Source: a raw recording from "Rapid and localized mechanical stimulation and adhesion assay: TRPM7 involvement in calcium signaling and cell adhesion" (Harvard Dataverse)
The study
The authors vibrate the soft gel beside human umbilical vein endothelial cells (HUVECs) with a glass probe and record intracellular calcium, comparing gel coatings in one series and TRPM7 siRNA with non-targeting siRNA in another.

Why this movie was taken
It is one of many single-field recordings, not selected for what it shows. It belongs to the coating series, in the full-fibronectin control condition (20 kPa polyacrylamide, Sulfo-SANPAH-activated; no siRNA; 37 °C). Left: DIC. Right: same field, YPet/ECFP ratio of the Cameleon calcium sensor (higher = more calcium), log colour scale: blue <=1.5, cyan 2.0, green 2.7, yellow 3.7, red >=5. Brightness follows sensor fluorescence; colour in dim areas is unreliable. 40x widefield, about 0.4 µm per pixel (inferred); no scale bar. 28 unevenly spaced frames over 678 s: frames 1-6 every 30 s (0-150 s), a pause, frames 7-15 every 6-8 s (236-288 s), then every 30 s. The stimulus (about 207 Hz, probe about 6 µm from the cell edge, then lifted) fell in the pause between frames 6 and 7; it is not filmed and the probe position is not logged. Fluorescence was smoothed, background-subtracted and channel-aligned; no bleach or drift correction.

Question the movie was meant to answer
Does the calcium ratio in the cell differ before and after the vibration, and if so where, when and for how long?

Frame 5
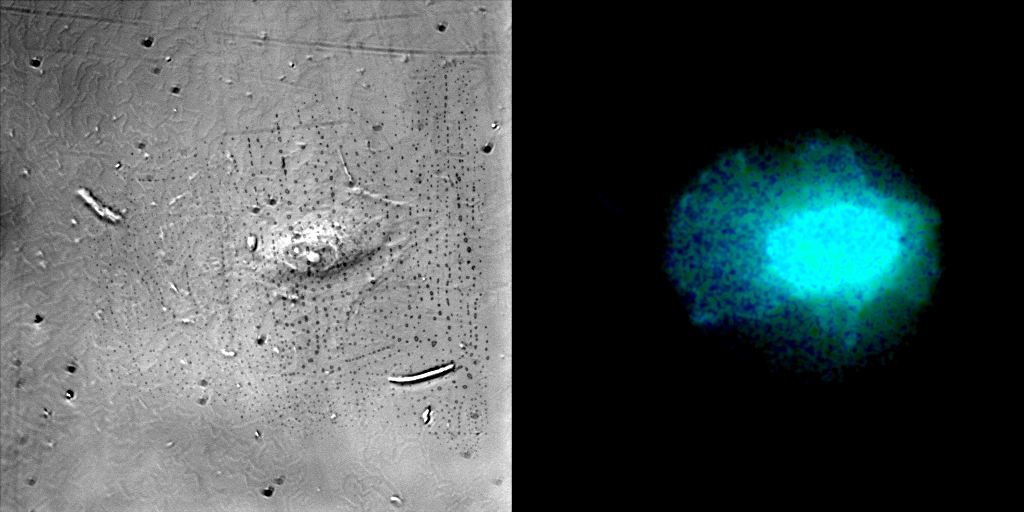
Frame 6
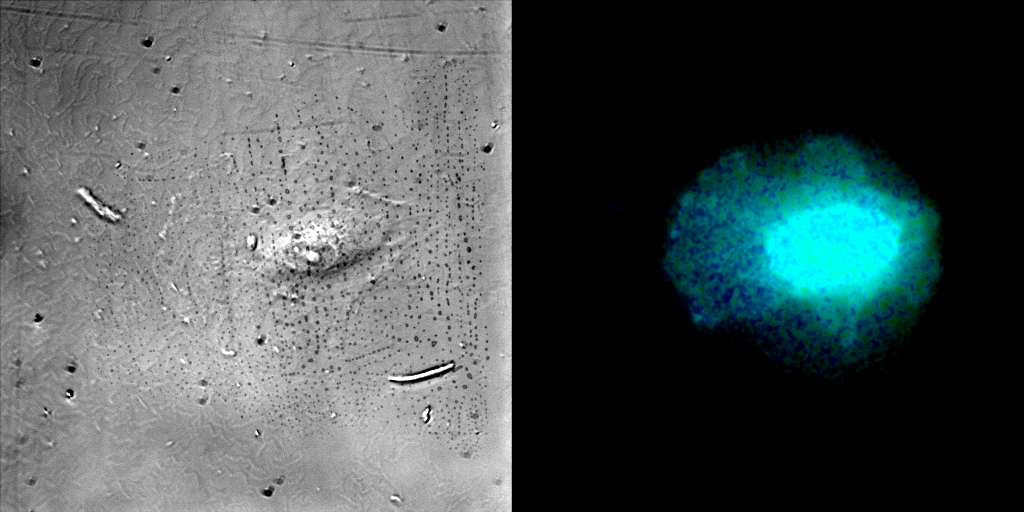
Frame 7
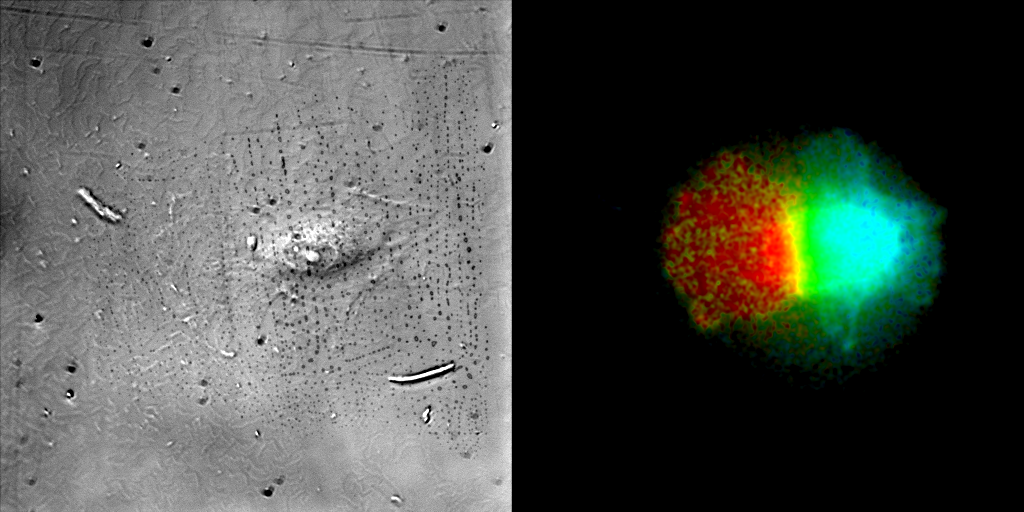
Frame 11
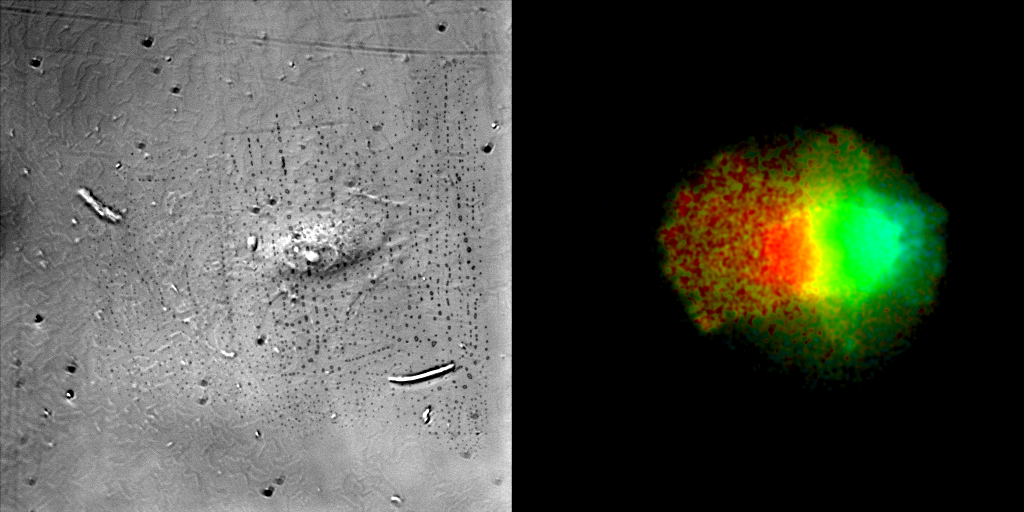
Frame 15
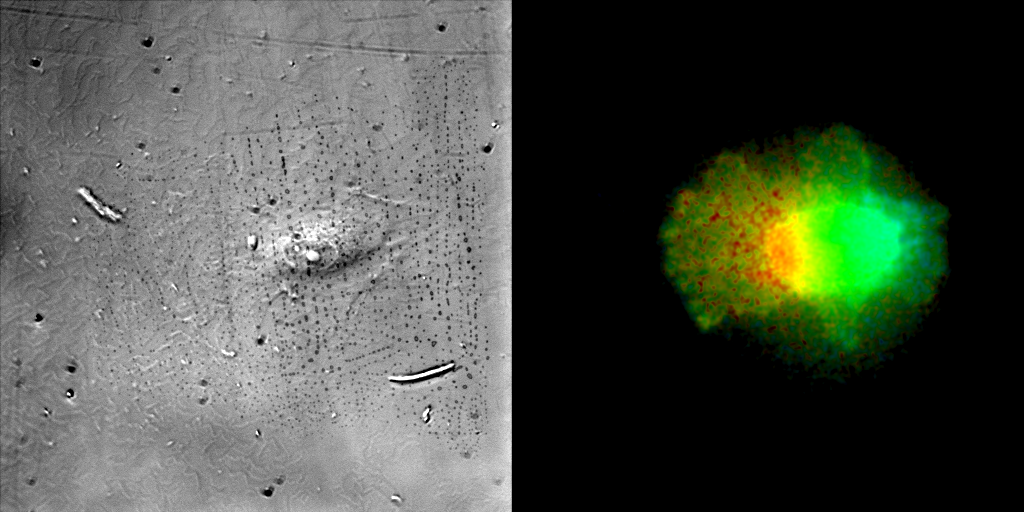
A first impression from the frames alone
Calcium forms a plateau with a nearly straight, pinned boundary inside one cell. Seen: in the first post-stimulus frame (236 s by schedule) the ratio is almost uniform, about 4.6-4.7, through the whole stimulated lamella. It then drops to near rest over about 15 µm, along a nearly straight line across the cell. The boundary advances 8-10 µm by 242 s, creeps a little further and stalls, and the two sides differ for minutes. Established: passive spread from a local edge source should grade away from that source, and a regenerative endothelial wave normally crosses the cell. Inference: a flat plateau with a sharp edge looks like a wave that filled the lamella and failed at the thick body, perhaps because stores there were refractory, depleted or outpaced by pumps. The main alternative is sensor saturation: a steep, saturating Cameleon response would flatten the high side and sharpen the edge of an ordinary diffusive gradient.

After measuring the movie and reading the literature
Calcium fills half a cell, then stops
In one blood-vessel cell, after the gel beside it was shaken, calcium was already at an even high level in about half of the cell when filming resumed, and ended in a nearly straight, soft-edged boundary that moved about 7-10 micrometres and then stopped; this fits a "local" response that the same line of work had already described, and its cause was not tested.

What is missing comes first: the stimulus was not filmed, the probe side is not logged, the sensor is not calibrated and no blocker was used. Cause is therefore inferred, and the full pattern is seen in one of six movies.

The pattern itself is real. Before stimulation the ratio is nearly uniform, 1.9 in the lamella and 2.0 in the body, with no edge in any of six baseline frames. At 236 s the left part of the cell reads 4.4-4.7 and the right end about 2.1. The half-height line between them is straight to 1.0-1.8 pixels over about 29 µm in frames 7-10, and the transition is 9 µm wide, later 13 µm: a steep gradient, not a wall. Its midpoint moves 7 µm in six seconds, under 2 µm in the next twelve, then drifts back. The display ceiling hides true values in frames 8-9. The line lies 12-20 µm inside the thick body, not at its margin, and the far half does rise slowly to about 2.5.

Repeats are partial. Two of three other control cells show a localised rise. One of them has an equally straight boundary, at peaks of only 3.1-3.7; the other's is irregular. Fast advance then stall appears in one of three other events measured. None has the flat plateau. The third control cell is high throughout; low-fibronectin and uncoated cells respond weakly or not at all.

Sensor saturation does not explain the edge, which persists here after the high side falls to 3.35-4.0; it may explain the early flatness. A narrow edge source with diffusion and a saturating sensor gives a flat top but neither the quick first step nor the stall. A source 48 µm wide fitted better in every pair of models. Adding a brief calcium-triggered release fitted best and reproduced the advance and arrest, but with more parameters, and all fits remain above the noise. That result speaks partly for the first reader's failed wave and I raised it to 25%.

I still prefer, at about 60%, a confined response: calcium entering over a broad part of the cell, perhaps with brief store release, spreading a short way against clearance. In 2011 a study using the same approach reported 20% of untreated HUVECs as local responders, more when stores were emptied or phospholipase C blocked. This cell meets that definition. The source paper says only that the response weakens with distance. What remains new is the measured shape and stall of one boundary: a well-resolved case of a known kind.

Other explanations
1. Regenerative, store-driven wave that failed inside the body: about 25% (raised after). For: fast advance then arrest; at x=261 the ratio still rises from 236 to 242 s; adding calcium-triggered release gave the best fit and reproduced the motion (53.8 -> 63.7 -> 67.0 -> 67.9 µm against data 54.0 -> 64.5 -> 66.7 -> 67.7). Against: with release, an edge-started source still fitted poorly (0.125); the good fit already needs a broad source; no travelling front is filmed before it slows; extra parameters.

2. Edge source, diffusion and saturating sensor only: about 8%. Gives a roughly flat top and a falling edge, but rms 0.164 (0.133 with a saturable pump), front 60.9 -> 63.1 and on to 71.3 µm with no stall, against 54.0 -> 64.5 then retreat from 67.7. Not excluded: 1D, thickness guessed from clipped brightness, limited optimiser steps, no 2D model.

3. Display or processing artefact: about 3%. The clip flattens frames 8-9 only in the high part; it cannot make an edge at ratio 2-4. Smoothing (1.5 px) is far below 23 px width. Widefield projection mixes thick and thin regions and could soften the edge or bias lamella ratios, but baseline shows only an 8% left-right difference. Sequential colour capture could distort frame 7, not a stalled edge.

4. Geometry or nucleus alone: about 4%. The line does not follow the body outline; thickness may still contribute.

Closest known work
NEAREST, PMC3203865 (opened in part): HUVECs on gel vibrated by a probe, improved ECFP/YPet Cameleon. Same: responses classed global (80% of untreated samples) or local (20%); local means restricted near the probe with little or no distal response. Thapsigargin, U73122 and Gd3+ gave a majority of local responses; EGTA abolished most. Differs: horizontal vibration, probe 13 µm away; no boundary shape, width or stall in the passages read. Left as new: only the measured shape and advance-then-stall of one boundary.

PMC4422584 (opened in part): source paper; localisation in words only.

PMC4300085 (opened in part): simulated abortive and propagating IP3-receptor waves; stronger pumps or wider cluster spacing favour abortive waves. Not endothelial or mechanical.

PMC13738708 (search abstract only): endothelial calcium front that stops about 197 µm from a laser wound, across cells rather than inside one.

PMC6692577 (search abstract only): TRPV4 entry triggering store release to spread endothelial signals, the opposite outcome.

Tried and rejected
- Display clipping as the whole cause: rejected for the edge and most of frame 7; it does hide frames 8-9.
- Saturation as the cause of the straight or stalled edge: not supported. As a cause of the early flatness: not rejected; another control cell clips at 5 through its body, so the sensor's true maximum is hidden.
- First model fit: discarded, the delay never moved; refitted, then repeated with 25-36 random starts, a saturable pump and calcium-triggered release. The repeat moved some weight from "confined, no wave" to "failed release wave".
- My first draft treated 2011-04-27 C6 as showing a similar straight boundary: withdrawn, its line is irregular.
- Pinning at the body margin: not supported by position.
- Apparent diffusion constant from edge widening: not used, since ratio is nonlinear in calcium.
- The later rise at the opposite pole in 2011-04-30 C6 was not pursued.

